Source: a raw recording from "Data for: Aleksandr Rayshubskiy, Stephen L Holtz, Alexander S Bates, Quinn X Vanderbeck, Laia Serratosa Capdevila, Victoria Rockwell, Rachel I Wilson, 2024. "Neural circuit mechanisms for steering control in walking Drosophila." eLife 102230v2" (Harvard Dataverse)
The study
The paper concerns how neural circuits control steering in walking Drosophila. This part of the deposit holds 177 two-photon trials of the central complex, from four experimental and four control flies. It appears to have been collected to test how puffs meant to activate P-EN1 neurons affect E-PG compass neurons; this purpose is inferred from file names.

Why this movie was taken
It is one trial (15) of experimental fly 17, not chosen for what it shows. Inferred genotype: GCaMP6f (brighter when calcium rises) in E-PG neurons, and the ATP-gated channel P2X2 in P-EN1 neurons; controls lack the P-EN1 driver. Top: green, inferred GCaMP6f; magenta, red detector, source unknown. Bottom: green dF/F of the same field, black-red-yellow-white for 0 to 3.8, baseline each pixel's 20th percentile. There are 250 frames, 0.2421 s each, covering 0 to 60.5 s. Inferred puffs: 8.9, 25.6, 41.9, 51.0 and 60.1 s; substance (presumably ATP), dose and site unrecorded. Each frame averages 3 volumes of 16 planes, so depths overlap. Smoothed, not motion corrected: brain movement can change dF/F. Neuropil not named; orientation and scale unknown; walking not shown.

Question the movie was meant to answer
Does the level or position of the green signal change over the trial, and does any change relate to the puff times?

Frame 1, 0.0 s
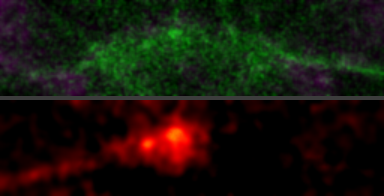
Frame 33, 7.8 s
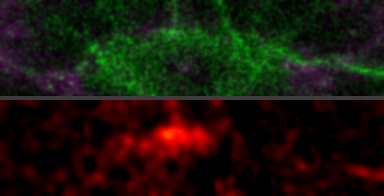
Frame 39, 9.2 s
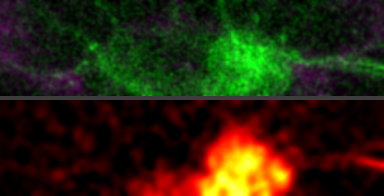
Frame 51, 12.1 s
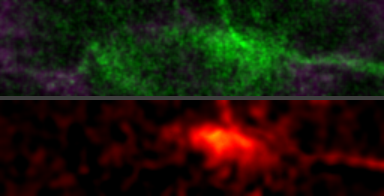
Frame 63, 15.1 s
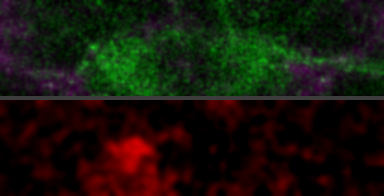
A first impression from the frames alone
The puff response reverses direction: E-PG activity is first driven down the flank, then climbs back. Frames: after the first puff the whole flank is active at 9.2 s. The peak is at the lower edge at 10.2 s and on the shoulder by 11.9-12.1 s. After the third puff the peak reaches the edge by 42.5-43.0 s and is back up the flank at 44.2 s. After the fourth it deepens along the edge from 51.5 to 51.8 s and lies higher by 54.4 s. Established: P-EN neurons project back to the ellipsoid body with an offset, so driving a subset can push the bump one way. Inference: the downward phase may be P-EN1-driven rotation and the upward phase a release or correction. The notes treat mainly the later climb; separating the two phases could separate direct drive from network or behavioural recovery.

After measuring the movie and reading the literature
Compass jumps to one place, then leaves either way
In all 18 puffs measured in three experimental flies the compass signal jumped to the same part of its ring within about a second and in 16 of them then left, eight times each way, so a fixed 'driven down, then climbs back' sequence is not a rule, although this one trial shows small downward drifts after three of four puffs.

Tests that the reader's claim needs, and that count against it or cannot be run, come first. A puff-averaged downward phase is absent: -3.9 +/- 4.7 degrees in this movie's four puffs, +5.7 +/- 3.8 in 14 puffs from other experimental flies. Other fly 17 trials, the whole ring, walking and pipette side were not available, so the proposed P-EN1-driven rotation and its release are untested.

Compass (E-PG) neurons hold one bump of activity on a ring. After the first puff here, the right flank lights up, the peak reaches the lower edge and 3 s later is on the shoulder, as the reader saw. Motion and clipping are small.

The descent is modest and not constant. By 0.3 s the bump is already at -38 to -51 degrees, and at -45 to -55 by 0.9 s. A single spatial profile explains over 99% of rise power in this movie. Yet three of four puffs then drift 14-27 degrees downward, one of them sending a lobe to the opposite flank, and a simulated stationary source with a fading old bump stays flat. So something small does move, or neighbouring neurons decay at different rates; in puffs 1 and 3 most of it follows the peak. Puff 2 shows none.

What repeats is capture. Lower-right signal rose after 18 of 18 puffs in four experimental movies (three flies) and, on average, not after 15 puffs in two control movies. The bump first left upward 8 times, downward 8 times, and not within 3 s twice. The climb in all four puffs here is thus one of two exits. Against a simple in-place capture, fly19_trial14 drifted up to +34 degrees during its rise, and some fly01 puffs precede lower-edge activity at about 1.5-2 s.

Could handling of the data make it? Each frame averages three volumes and overlapping depths, smoothed, so a fast early sweep under 0.25 s would be hidden and depth differences could appear as a small shift. The cropped lower edge biases angles near -90. Neither produces the large climb or the control difference, but they could affect the small drifts.

The source paper already reports P-EN1-evoked bump jumps, rare in controls, followed by variable-delay turns that return the bump in 40% of trials; captions of Fig 4C1 and 4E suggest such traces. Whether these climbs are behavioural returns is inference. What is left as new is the small drift in one trial.

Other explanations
1) P-EN1-driven rotation in one direction, then release, as proposed (about 10%). For: 3 of 4 puffs here drift down beyond a stationary null; offset P-EN projections are known. Against: puff 2; most drift in puffs 1 and 3 follows the amplitude peak; the 14 other puffs average the opposite sign. Pipette side could make direction fly-specific; not recorded, not testable.
2) Spontaneous turning accounts for the small drifts and the exits (about 12%). For: signs and sizes vary. Against: nothing decisive; needs ball data.
3) Brain motion or mechanical puff artefact for the capture (about 1%). Against: shift at most 1.2 px here (up to 2.6 px in fly19_trial14); controls lack the gain.
4) Display scaling, clipping or old-bump fading as sole cause (about 2%). Against: green panel barely clips, simulation flat. The dF/F panel does clip up to 2.5% at peaks.

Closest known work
Nearest opened: PMC12279373 (passages and Methods), the source. Same: P-EN1/P2X2 puffs, EPG bump jump, later return by turning, control without driver. Left as new: only the sub-second drift after 3 of 4 puffs in one trial. PMC5440168 (passages opened): P-EN/E-PG activity offset with turning and E-PG responses to P-EN activation; no in vivo puff trajectory in the passages read. PMC10881393 (passages opened): virtual rotation shifts the bump, flies return; different perturbation. Green et al. 2019, cited by the source for jumps and compensatory turns: searched, not found in the accessible set, not opened. PMC5306390: abstract opening only.

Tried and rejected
Motion and clipping as causes. Peak-pixel tracking: sticks to the cropped edge, not used. Right-half centroid: puff 1 from -4 to -23, puff 2 flat near -14. Old-bump fading as the source of drift: rejected by simulation. Raw dF weighting instead of dF/F: same signs or zero in experimental puffs. My first exit count from end angles (4 up, 8 down) was wrong because end angles hide the path; recounted along the path. Not run or not possible: other fly 17 trials (not offered), full-ring imaging, walking, pipette side. Puffs at 60.1 s (fly 17) and 59.8 s (fly19_trial26) lack follow-up; fly01 puffs at 38.9 and 40.9 s were left out as too close to others. No-puff movies unopened (limit of 5).

